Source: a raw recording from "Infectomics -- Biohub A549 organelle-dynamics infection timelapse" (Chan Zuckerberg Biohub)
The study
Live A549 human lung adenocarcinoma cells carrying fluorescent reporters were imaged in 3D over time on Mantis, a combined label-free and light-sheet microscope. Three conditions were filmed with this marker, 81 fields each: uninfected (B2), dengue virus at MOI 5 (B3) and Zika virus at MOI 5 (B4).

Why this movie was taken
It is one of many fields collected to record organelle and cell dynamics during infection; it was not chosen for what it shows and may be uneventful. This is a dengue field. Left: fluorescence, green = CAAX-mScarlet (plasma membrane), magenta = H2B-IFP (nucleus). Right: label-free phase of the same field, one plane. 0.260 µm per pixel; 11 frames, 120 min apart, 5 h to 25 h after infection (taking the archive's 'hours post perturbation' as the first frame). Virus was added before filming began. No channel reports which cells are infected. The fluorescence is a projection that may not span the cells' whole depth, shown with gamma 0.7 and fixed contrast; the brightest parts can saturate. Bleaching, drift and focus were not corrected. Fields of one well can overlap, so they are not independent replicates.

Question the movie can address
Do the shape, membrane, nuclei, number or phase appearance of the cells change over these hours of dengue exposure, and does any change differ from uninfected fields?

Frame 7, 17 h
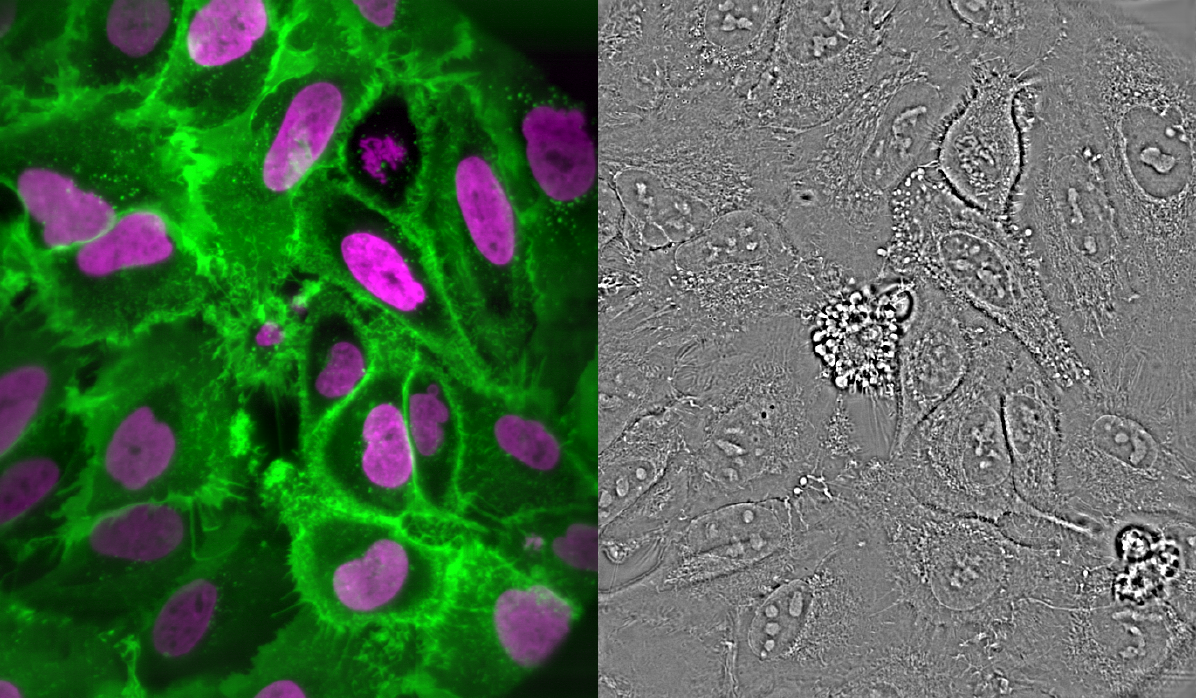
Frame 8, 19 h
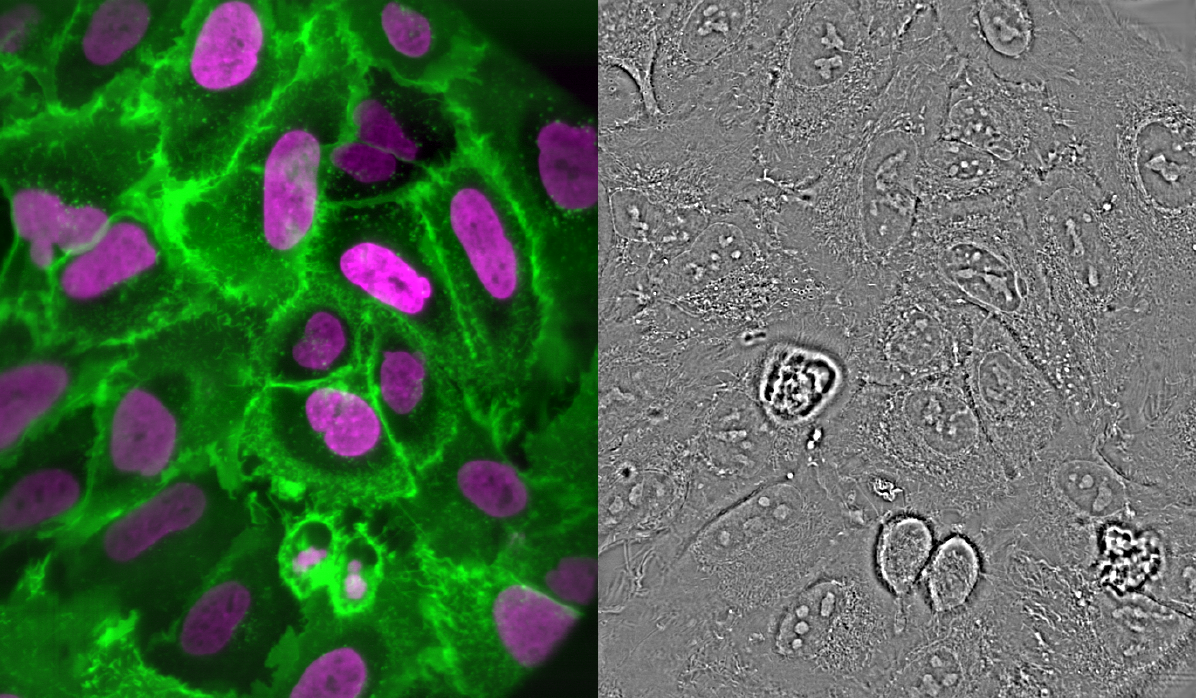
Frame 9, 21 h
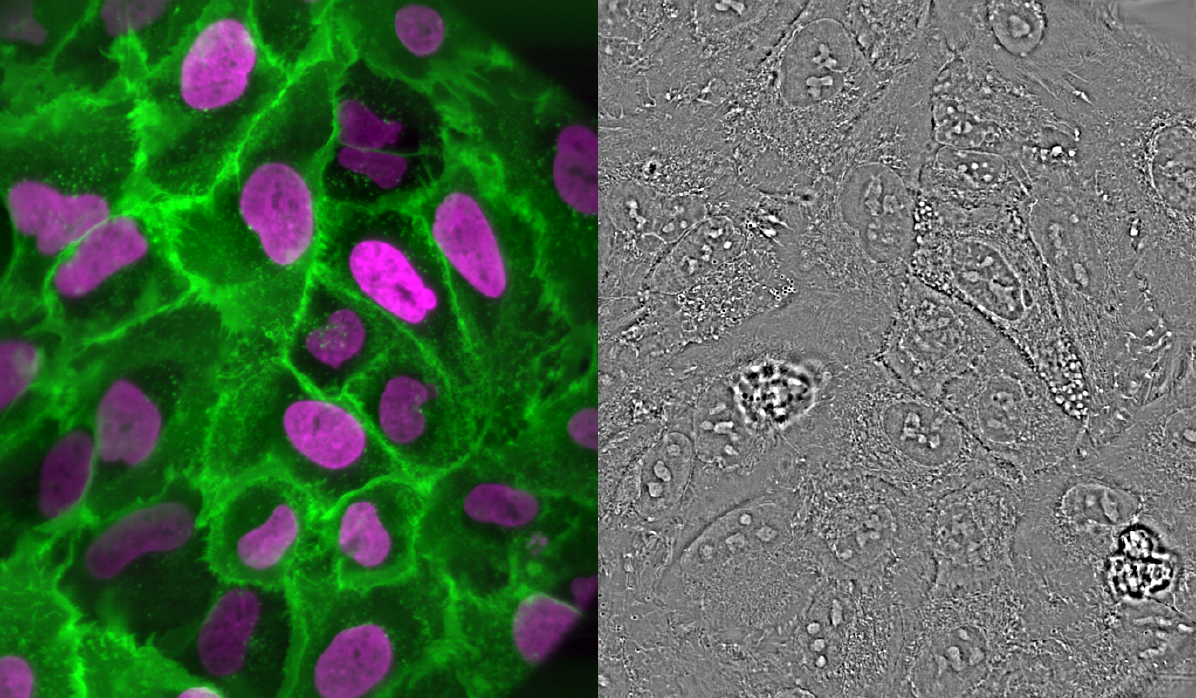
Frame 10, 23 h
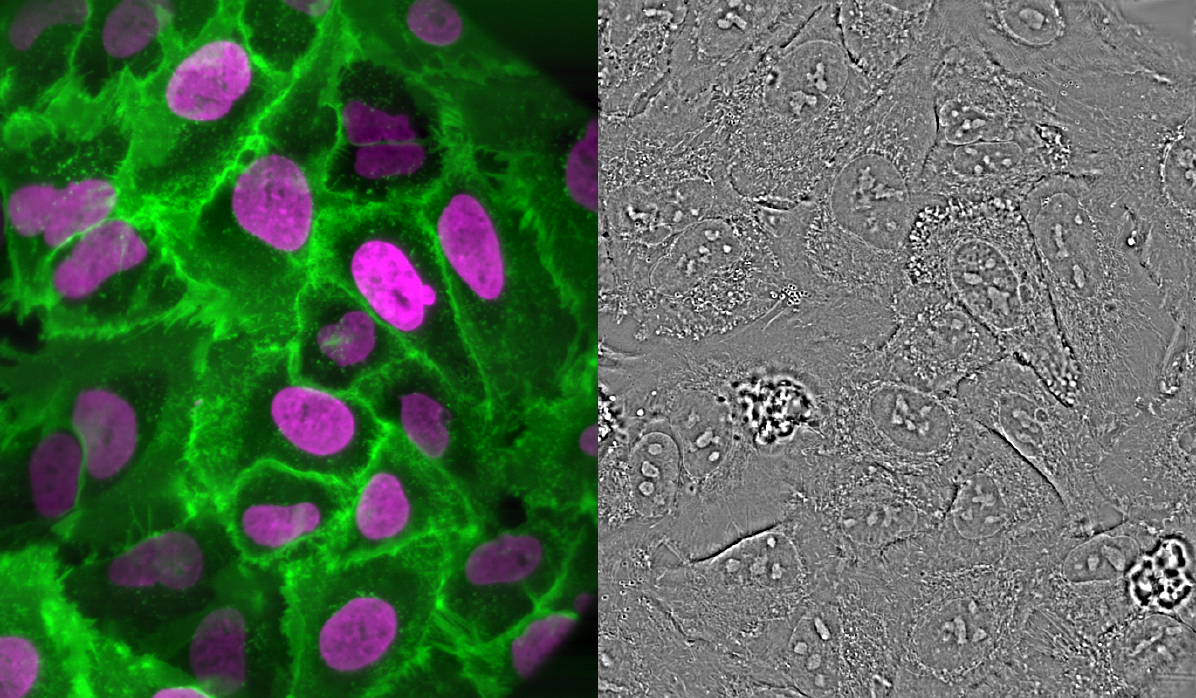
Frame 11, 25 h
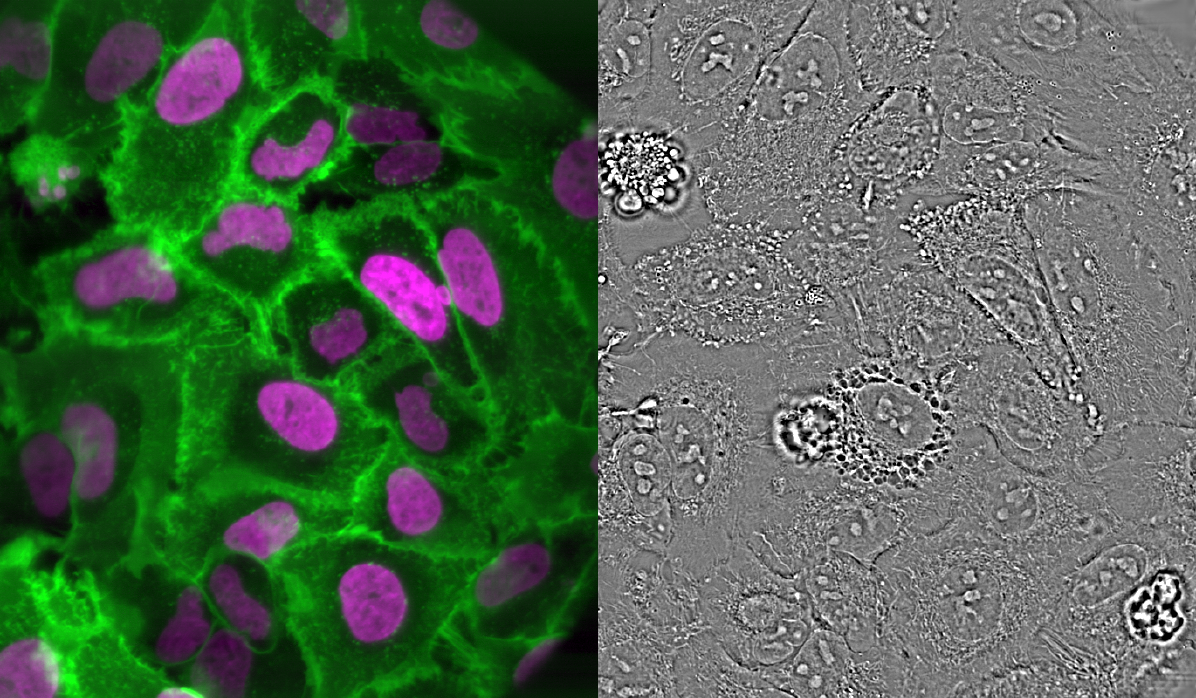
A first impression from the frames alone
Foam of phase-dark vacuoles appears within 2 h around an intact interphase nucleus. Seen: at 23 h this cell has ordinary cytoplasm. At 25 h a ring of many similar-sized phase-dark vacuoles fills the cytoplasm around a smooth nucleus with nucleoli, and CAAX does not outline them. Known: Zika makes cytoplasmic vacuoles in neural progenitors, and dengue activates the unfolded protein response in A549 cells. Inference: the lack of CAAX makes plasma-membrane-derived macropinosomes less likely and leaves swollen ER or endolysosomes. According to the notes, a second dengue field foams at the same hour without touching a corpse and three uninfected fields do not, so debris uptake alone is a weaker explanation. This may be a paraptosis-like route distinct from the blebbing deaths in the same field.

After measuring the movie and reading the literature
Dengue-exposed cell fills with vacuoles within two hours
Between 23 and 25 hours after dengue virus was added, one living lung cell with a normal-looking nucleus filled with dozens of small dark vacuoles; two more dengue-exposed cells and three Zika-exposed cells showed vacuoles and no cell in two uninfected fields did, but the dengue count is too small to show that the virus is the cause.

What cannot be tested comes first: no channel marks infection, ER or lysosomes, the film ends as the foam appears, and a blind count of all 243 fields was not possible. Cause, compartment and fate are therefore inference.

Dengue and Zika viruses replicate on the endoplasmic reticulum (ER). Zika-infected cells can fill with ER-derived vacuoles, described as paraptosis-like. Does one cell in a dengue field do something similar?

The event is real. At 21 and 23 h the cell has ordinary granular cytoplasm; at 25 h over fifty dark, bright-walled vacuoles, mostly 1-2.3 µm across, surround its nucleus. Dark area in the perinuclear ring goes from 8% to 24%. The nucleus hardly changes in area or H2B brightness. Neighbours in the same plane are unchanged, so whole-frame focus or display scaling did not produce it. Phase is a single plane, however, so vacuoles lying elsewhere at 23 h cannot be excluded. The CAAX ratio at the walls is 1.06, but fluorescence is a projection and could hide a rim.

By eye and unblinded, 3 of about 45 cells in three dengue fields were vacuolated, 3 of about 12 in one Zika field, and 0 of about 33 in two uninfected fields (denominators). The dengue excess over uninfected is not significant (p about 0.19 by hand); the Zika excess is suggestive (about 0.015), from one field. In dengue field B3_003001 one cell's thread-like network became a honeycomb over 21-25 h, and another gained a few clefts along its nuclear edge. Dengue field B3_006004 had none. In the Zika field one cell kept large perinuclear vacuoles from 19 to 25 h without nuclear condensation. Uninfected fields showed none.

Virus-associated vacuolation, possibly of ER, is the best reading. Against it: the main cell's vacuoles are rounder and smaller than the Zika ones; Zika vacuole walls carry slightly more CAAX (1.13-1.22); debris lies near some vacuolated cells; fields differ in density; and the control received no vehicle. Swollen endolysosomes remain the main rival. The ring detector's two highest scores were in B3_006004 at corpse positions.

No paper accompanies the record. The nearest opened papers report dengue-linked vacuoles in blood monocytes and Zika vacuoles in myoblasts. What is left as possibly new is the live onset in three dengue-exposed epithelial cells. The principal Zika paper was not openable.

Two folders not opened by me were measured inadvertently in a check and are excluded.

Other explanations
1) Swollen endosomes/lysosomes or autophagic vacuoles, including response to debris (about 30%). For: round, similar-sized vacuoles; the cell abuts a remnant at 25 h; a bead-like debris strip lies near the B3_003001 cells at 25 h and debris lies near the left Zika cell. Against: the ring surrounds the whole nucleus, and the central and lower-right Zika cells show no corpse contact at onset. 2) Macropinosomes/methuosis (about 10%). For: methuosis has been induced in A549 by a drug (abstract); mild CAAX wall excess in Zika cells. Against: no clear CAAX rim in the main cell, a weak test. 3) Non-viral well effect (about 25%, overlaps 1 and 2): controls received no virus or vehicle, one well each; Zika and B3_003001 fields look sparser than controls. 4) Plane or display artefact (under 5% for the main cell): neighbours unchanged; but phase is one plane, so vacuoles present earlier in another plane cannot be excluded and the 2 h onset is an upper-level reading of one plane. 5) Lipid droplets (under 3%): expected phase-bright like the granules; these are dark.

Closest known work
Nearest opened: PMC8121593 (passages read): dengue coculture vacuolates blood monocytes at 24 h (82.5% vs 24.1% mock), linked to TNF-alpha; same virus and time, but phagocytes, fixed stain, no ER origin shown. Nearest for mechanism, opened: PMC7508361 (passages read): Zika-infected myoblasts, caspase-independent paraptosis-like vacuolation; says it is unclear whether paraptosis is general. PMC6971992 (review, passages read) and PMC9555206 (passages read; vacuoles in 88% of infected neural progenitors): Zika, ER-derived vacuoles. PMC5470047 (Monel 2017): not openable; known only through those papers: Zika, HeLa, fibroblasts, astrocytes; whether dengue was tested there I could not check. PMC3847886, PMC4823927 (abstract openings only): dengue and ER stress, no vacuoles mentioned there. PMC9431523 (word search): Zika in A549 by impedance; 'vacuol' not found. Left as possibly new: live label-free onset of vacuoles in a dengue-exposed epithelial cell line, in 3 cells.

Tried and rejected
A blob-density detector and a local dark-minus-bright score mainly found corpses and were not used; the first gave the main cell's field 22 in frame 11 but dengue B3_006004 reached 20 and uninfected fields up to 14, so it separates poorly. The per-nucleus ring measure found known positives (main cell 0.138; central Zika cell 0.101-0.141 over frames 8-11; highest uninfected 0.061), but most other dengue hits lie at corpse positions, including the two highest scores of all (0.201 and 0.159, B3_006004), one Zika hit of 0.130 is at 5 h (not inspected singly), and it missed the dim-nucleus B3_003001 cells; it gives no frequencies. Backward tracking jumped to another nucleus at frames 5-7; discarded. CAAX outlining: not clear in the main cell, mildly present in Zika cells. B3_006004's granular cell at 25 h was rejected as a repeat because its bodies are bright.

